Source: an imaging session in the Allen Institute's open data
# Motor cortex waits for the spout, and its noradrenaline axons mark the start of movement

In this session one neuron in a mouse's motor cortex was wired to a water spout, so that its activity pulled the spout toward the mouth. The mouse was rewarded on 139 of 142 trials, which looks like skilled control. Yet the neuron's largest burst came a quarter of a second after the water, too late to have earned it. Noise flickering on its resting glow was usually enough to bring the spout in.

The surrounding circuit behaved as though the spout were in charge. When the spout was slowed partway through the session, the cortex did not push harder. It postponed its activity until the spout came close. Noradrenaline axons running through the same tissue gave a short pulse as the mouse began to move, and the pulse ended whether or not water had arrived.

## The circuit and the experiment

Layer 2/3 of motor cortex is a recurrent network that combines sensory input with signals about ongoing movement and passes the result to the output neurons below it. It also receives thin, branching axons from the locus coeruleus, the brainstem nucleus that supplies the cortex with noradrenaline. Noradrenaline is linked to arousal, effort and plasticity. Its timing therefore matters: it could tell the cortex that an action is starting, or that an action has paid off.

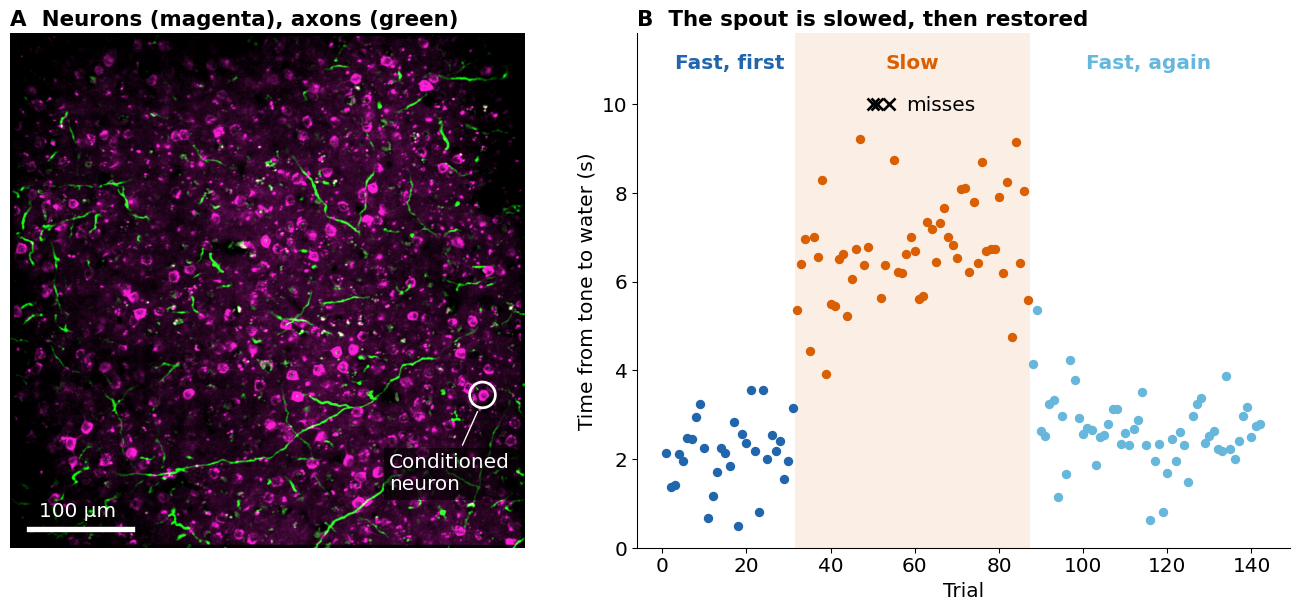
Both elements were visible in this eight-month-old female mouse (panel A). Cortical neurons carried the red calcium sensor jRGECO1a, and locus coeruleus axons carried the green sensor jGCaMP8s. A half-millimetre square of primary motor cortex, about 200 µm deep, was imaged 19 times a second for 20 minutes. It held 245 active neurons. Single axons gave noisy signals, so their light is pooled. Response sizes are percentage changes in fluorescence, an indirect measure of firing; noradrenaline release itself was not measured.

Each trial began with a tone and the spout out of reach. The brighter the chosen cell, called the conditioned neuron, the faster the spout stepped forward. Nine steps covered about 6 mm. If they were completed within 10 s, the next lick released water. The tongue could usually touch the spout one or two steps early, so most trials included a few dry licks.

After 31 trials the coupling between neuron and spout was weakened fourfold. It was restored 56 trials later (panel B). The median wait for water went from 2.2 s to 6.6 s and back to 2.6 s. This change pulls apart two things that normally go together: time since the tone, and distance to the spout. How much earlier training the mouse had is not known.

The brain also shifted slightly in depth on each approach, probably as the jaw and tongue strained forward. Inert fluorescent granules in the tissue revealed this shift, and its estimated optical effect has been subtracted from the neurons' signals. No video was available, so the shift serves as a stand-in for movement, and reaching is inferred from it and from tongue contacts.

## Water switches the cortex from one group of cells to another

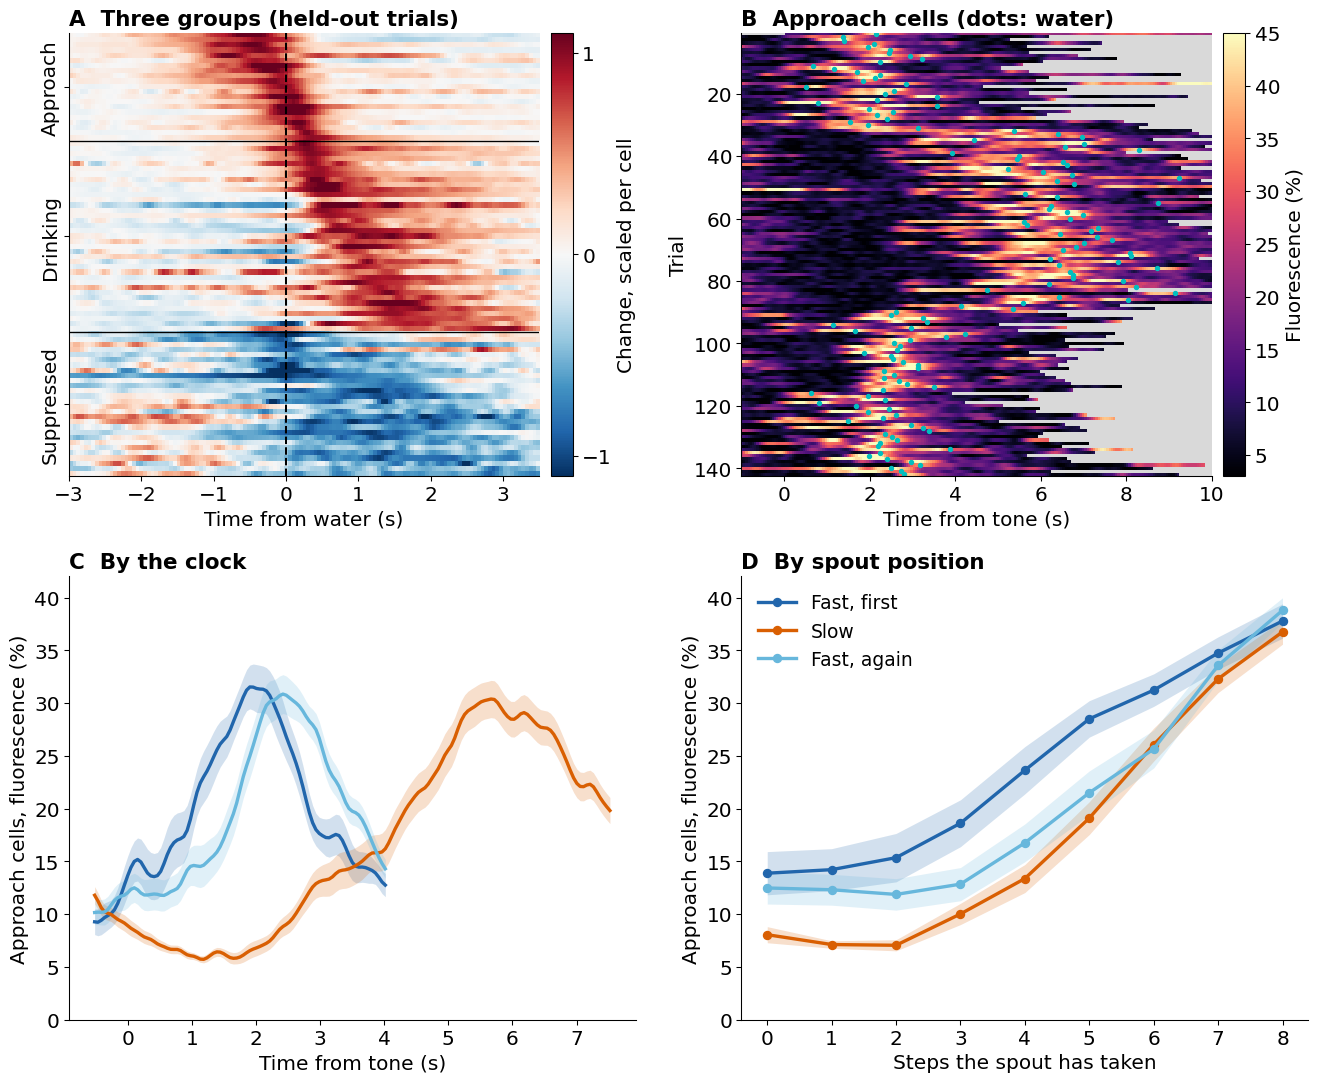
One hundred of the 245 neurons (41%) changed their activity reliably during the trial, against about one when the timing was shuffled. They formed three broad groups (panel A). Twenty-seven approach cells (11%) rose before the water, typically by 20%. Forty-one drinking cells (17%) rose after it, typically by 15%. Thirty-two cells (13%) were most active between trials and during the wait, and were suppressed around the reward. The tone and the withdrawal of the spout excited only four cells.

The active cells formed a sequence, with most peaks falling between 0.6 s before the water and 1.9 s after it. They kept their order across fast and slow blocks (rank correlations 0.71 to 0.85). The groups were intermingled: a cell's nearest responsive neighbour belonged to the same group 34% of the time, the same as chance.

Licking alone did not trigger the handover. On 69 trials the mouse licked a dry spout for more than 0.4 s. The first dry lick raised the approach cells by 10 percentage points and the drinking cells by 4. Later dry licks, seen on 21 trials, lowered the approach cells by 4 points and barely moved the drinking cells. The lick that brought water lowered the approach cells by 9 points and raised the drinking cells by 9. Drinking cells were halfway to their plateau about 0.25 s after water, and approach cells were halfway down by 0.4 s.

The likeliest explanation is a change of motor programme, from stretching for a distant target to lapping at a near one. Licking did speed up at this moment, from 5.1 to 6.7 contacts a second. These cells need not represent the value of the water at all.

Motion could account for a good part of the apparent response in this tissue. Without the correction, 161 cells would have seemed responsive. In green light, where the neurons report no activity, the same correction removed most, but not all, of the false responders. The group sizes are therefore approximate: other reasonable corrections give up to about 125 responsive cells and 45 approach cells.

## Approach cells follow the spout more than the clock

Approach cells reached half their peak 1.2 s after the tone in the first fast block, 4.2 s after it in the slow block, and 1.7 s after it when speed returned (panels B and C). Measured in spout steps, these moments were much alike: 4.5, 5.4 and 5.9 steps. Just before the last step the cells reached nearly the same level in all three blocks (panel D).

Their dependence on position in the fast blocks predicted 47% of their variance in the slow block. Their dependence on elapsed time predicted none of it. The population, leaving out the conditioned neuron, gave the spout's position in slow trials with a median error of 1.1 steps, using a readout built only on fast trials. Readout and true position correlated at 0.73, or 0.69 for the 93 cells least sensitive to motion. Shuffled timing rarely exceeded 0.30. The tissue shift alone did about as well as the neurons (0.70), so they may simply be reporting the mouse's movement.

The adjustment took about two trials. On the first slow trial the approach cells fired on the old schedule, reaching 39% around the time water used to come. On the second they reached 16%, and on the third 5%. That hints at a timing expectation which was quickly dropped, although it rests on a single transition.

These cells are probably not a pure map of distance. Within the slow block, position beat elapsed time only modestly, explaining 50% of the variance against 41%. The cells also responded, more weakly, to movements made when no water was near (13%, against 22% for the somewhat larger movements followed by water). The best reading is that the nearing spout releases a reaching movement, and the cells take part in that movement. In the published version of this task, a pole on the spout touches the whiskers and signals its distance (bioRxiv, 2026; PMC12991118). Whisker input is a plausible trigger here, but it was not measured.

## The conditioned neuron fires hardest after it has been paid

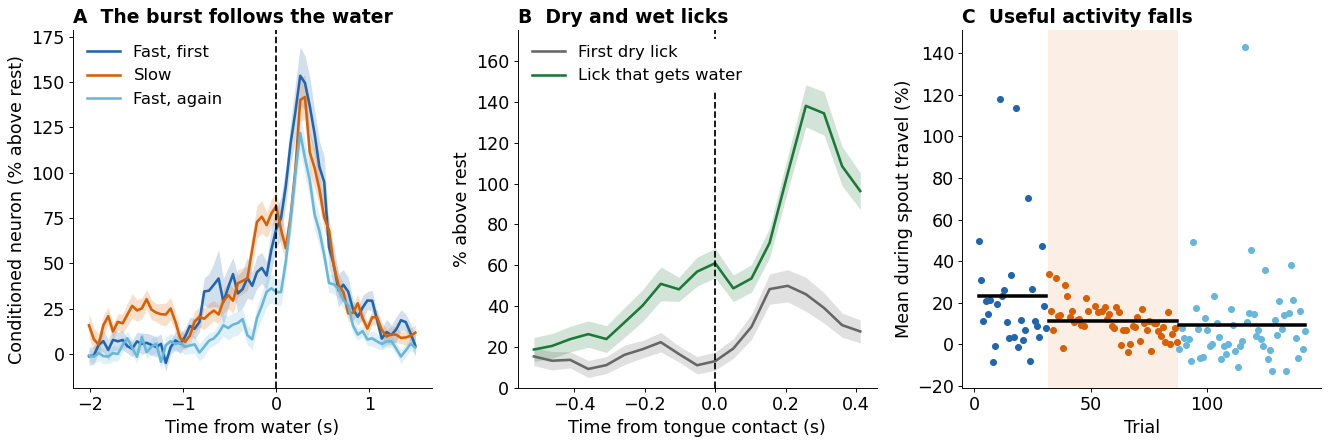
The conditioned neuron really was connected: in the slow block, its brightness predicted the length of each of the spout's journeys with a correlation of 0.9. It belonged to the approach cells, and it brightened as the spout came near. Its main burst, however, began about 0.15 s after the rewarded lick and peaked at 0.26 s, 145% above rest (panel A). At most one other cell in the field jumped more at that moment.

On 95 of 138 rewarded trials, the neuron's highest point came after the water. Of all its signal above rest from the tone until one second after water, 60% fell in that final second, when the spout had already stopped.

Touching the spout explained only part of the burst. On trials with both kinds of lick, the first dry contact raised the cell by 24 percentage points and the wet contact by 59 (panel B; p = 0.003). Later dry contacts did not raise it at all. The surrounding tissue showed no such jump, nor did the cell's green fluorescence, which argues against contamination and motion. The burst could reflect water on the tongue, the valve's click, or the first movement of drinking. The recording cannot separate these.

## The neuron was hardly needed, and its useful activity faded

The brightness at which the spout began to move was set low. In a 100 s recording before the task, the neuron's raw signal exceeded it 73% of the time. A single bright frame could trigger a step. The spout therefore crept forward on measurement noise riding on the resting fluorescence, and on whatever small events lay hidden in that noise. During the task, 71% of the intervals between steps contained no detectable calcium transient.

Transients did help, shortening a slow step from 0.92 s to 0.57 s. But a journey made entirely of quiet steps would have taken about 7.8 s in the slow block, against the actual mean of 6.7 s. In the last block, quiet steps would have taken 2.8 s against an actual 2.6 s. Simulated noise around the resting level met the 10 s limit on 80 to 90% of slow trials, whereas the same glow without noise never did.

The neuron's activity during spout travel fell from a mean of 23% above rest in the first block to 11% in the second and 9% in the third (panel C). A few very short trials inflate the first mean; the medians were 13%, 10% and 4%. Activity declined steadily even within the slow block, when more firing would have saved the most time (rank correlation with trial number, −0.55). From first block to last, this was the third-largest drop among all 245 cells, or the fifteenth by the medians. The other approach cells slipped only from 17% to 14%, and the conditioned neuron's resting brightness changed by about 1%, so bleaching is an unlikely cause.

This runs against the usual result. In the published study of this task, conditioned neurons roughly doubled their activity within 40 trials. A reasonable guess is that this mouse had little to gain, since waiting was almost always rewarded. Growing satiety may have contributed. Either way, a 98% success rate was no evidence of learning in this circuit.

## Noradrenergic axons pulse at the start of the action

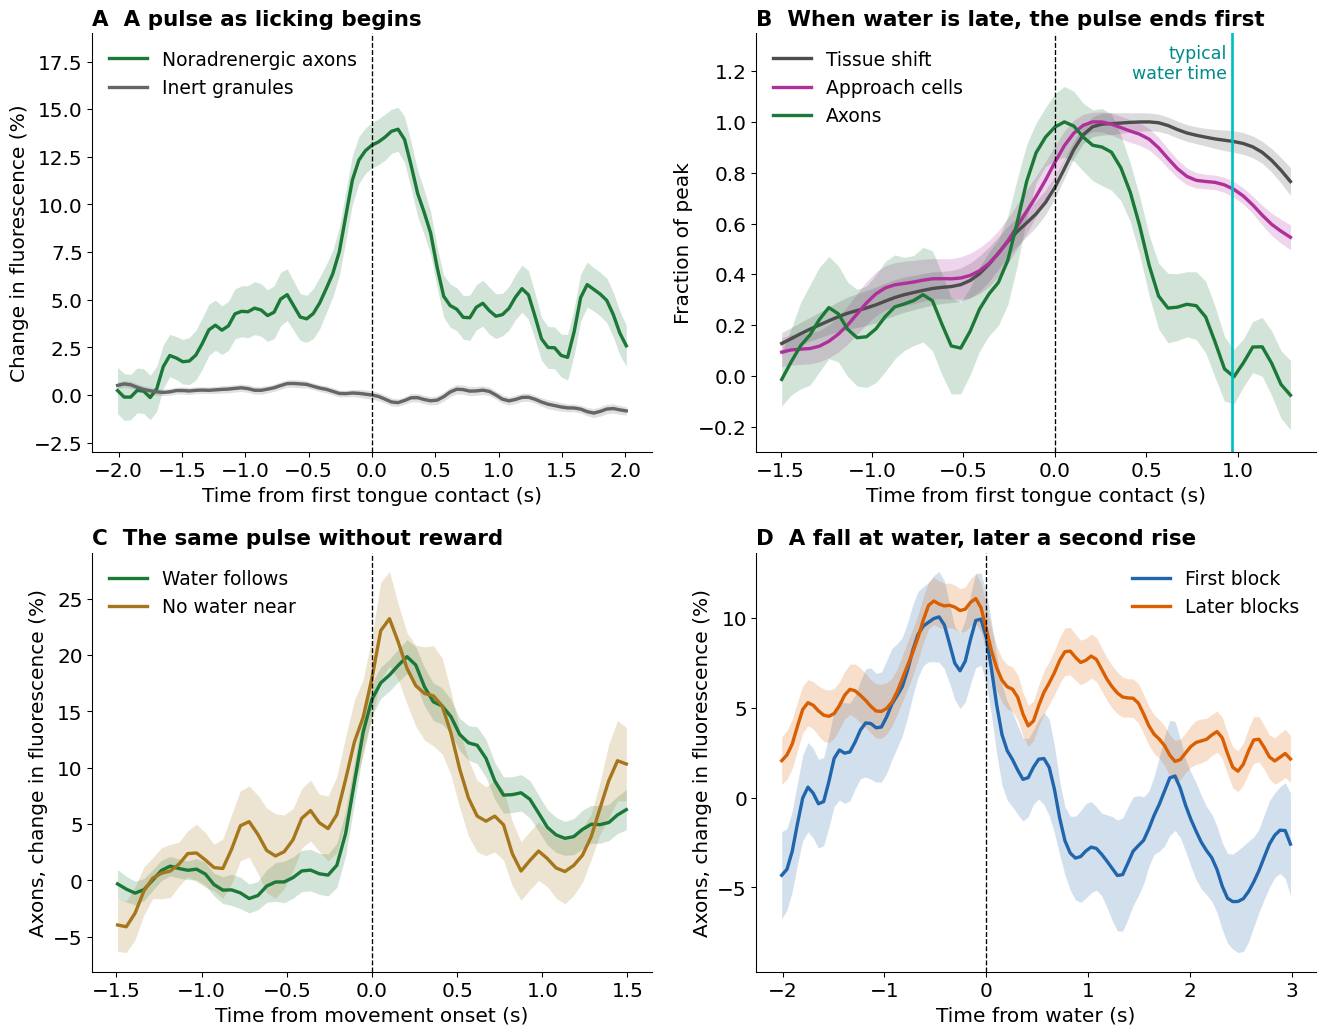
The locus coeruleus axons brightened by 13% around the tongue's first contact with the spout (panel A). The largest of 1,000 shuffles gave 4%. The scale is approximate, and the purest patches of axon rose about twice as much. The steep rise began about a quarter of a second before contact, and the pulse was largely over 0.6 s after it. The tone produced no clear response over the session (1 ± 1%, mean and standard error), although there was a hint of one in the first block.

The 27 trials in which water came more than 0.7 s after first contact are the most telling (panel B). The axons rose by 14% at contact but had fallen back to 3% just before the water. Meanwhile the approach cells kept about four-fifths of their response, and the tissue remained displaced. The axons marked the beginning of the attempt, while the cortical cells stayed active until it succeeded.

This mismatch also argues against a motion artefact, which should last as long as the displacement. Two further observations agree. Inert granules, pooled in the same way, barely changed. And although single stretches of axon brightened or dimmed with depth, these effects largely cancelled in the pool, and 12 of 13 stretches still rose after allowing for them.

The pulse did not need an imminent reward. It measured 16 ± 1% at 82 abrupt movements that were followed by water, and 16 ± 3% at 20 movements with no water in the next 2.5 s (panel C). Nor did it need the tongue to touch the spout, so it may accompany movements other than reaching. At abrupt movements the axons reached half height about 0.15 s before the approach cells. The green sensor is faster than the red one, so this lead does not show that noradrenaline starts the cortical response.

Other work fits this picture. Locus coeruleus neurons fire just before learned actions, in proportion to the effort involved (reviewed in Frontiers in Neural Circuits, 2021; PMC8215268). Their cortical axons also follow whisking and locomotion (eLife, 2023; PMC10238096). A shared command to act probably drives both the axons and the approach cells.

Axons in the two halves of the field fluctuated together (correlation 0.45). Trial events and licking explained about 30% of that shared variance, and adding movements, above all their onsets, raised this to about 60%. The remainder still correlated with the approach cells, at 0.21 against a shuffle limit of 0.03. It may reflect arousal or small unrecorded movements. Some of the agreement between halves could come from single axons that cross the field.

## Water brings no prompt noradrenergic burst, but a late rise appears

In the half second after water, just when the conditioned neuron was bursting, the axon signal fell by 6 percentage points (panel D). Much of this fall is probably the end of the movement pulse.

A smaller, later component seemed to emerge. Between 0.7 and 1.4 s after water, the axons sat 3% below their level at the tone in the first block, but 7% above it in the later blocks (p < 0.001, though not every way of pooling the axons gave a reliable difference). The change appeared at about the time the spout was slowed, and it persisted after speed was restored. The granules showed no matching rise, but the green background light had dropped abruptly ten trials before the switch.

Cortex-projecting locus coeruleus neurons can signal errors in reward prediction (Nature, 2026; PMC13754599). One guess is that the slow block made water less certain and so more salient. The evidence for that is weak: the rise did not reverse when the task became easy, it was noticed after the fact, and a single switch cannot be told apart from time passing. Nearly every trial was rewarded, so this session says little about how the axons treat a truly unexpected reward.

## The block leaves a mark, but the previous trial leaves little

Drinking cells stayed active longer when water was scarce. They remained above half their peak until 3.4 s after water in the slow block, against 2.6 s and 2.3 s in the fast blocks. The mouse also kept licking later in that block, although licks were usually recorded for only about 2.5 s after water. From trial to trial, these cells tracked the number of licks in the first two seconds (rank correlation 0.34) and ignored the length of the preceding wait (−0.07). Their prolonged response probably reflects longer drinking bouts.

Within a block, the length of the previous trial had no consistent effect on the approach cells, the drinking cells, the conditioned neuron or the axons. All correlations were about 0.2 or smaller in size. A larger noradrenergic pulse also did not predict more activity in the conditioned neuron on the next trial (correlation about 0.1 in size). The pooled axon signal is noisy, so a weak teaching effect could have been missed.

## What this adds up to

In this one mouse, on one day, motor cortex ran a stable sequence of waiting, reaching and drinking. The spout's approach started the sequence, and water moved it on. Noradrenergic axons were briefly active as movement began. The conditioned neuron kept its place late in that sequence, even though firing earlier would have brought water sooner.

One speculation follows from the timing. If noradrenaline helps to strengthen whichever synapses are active when it arrives, a pulse tied to movement onset would favour the reach itself, whatever had brought the spout in. Testing that would take a session in which the spout stays still unless the neuron fires.

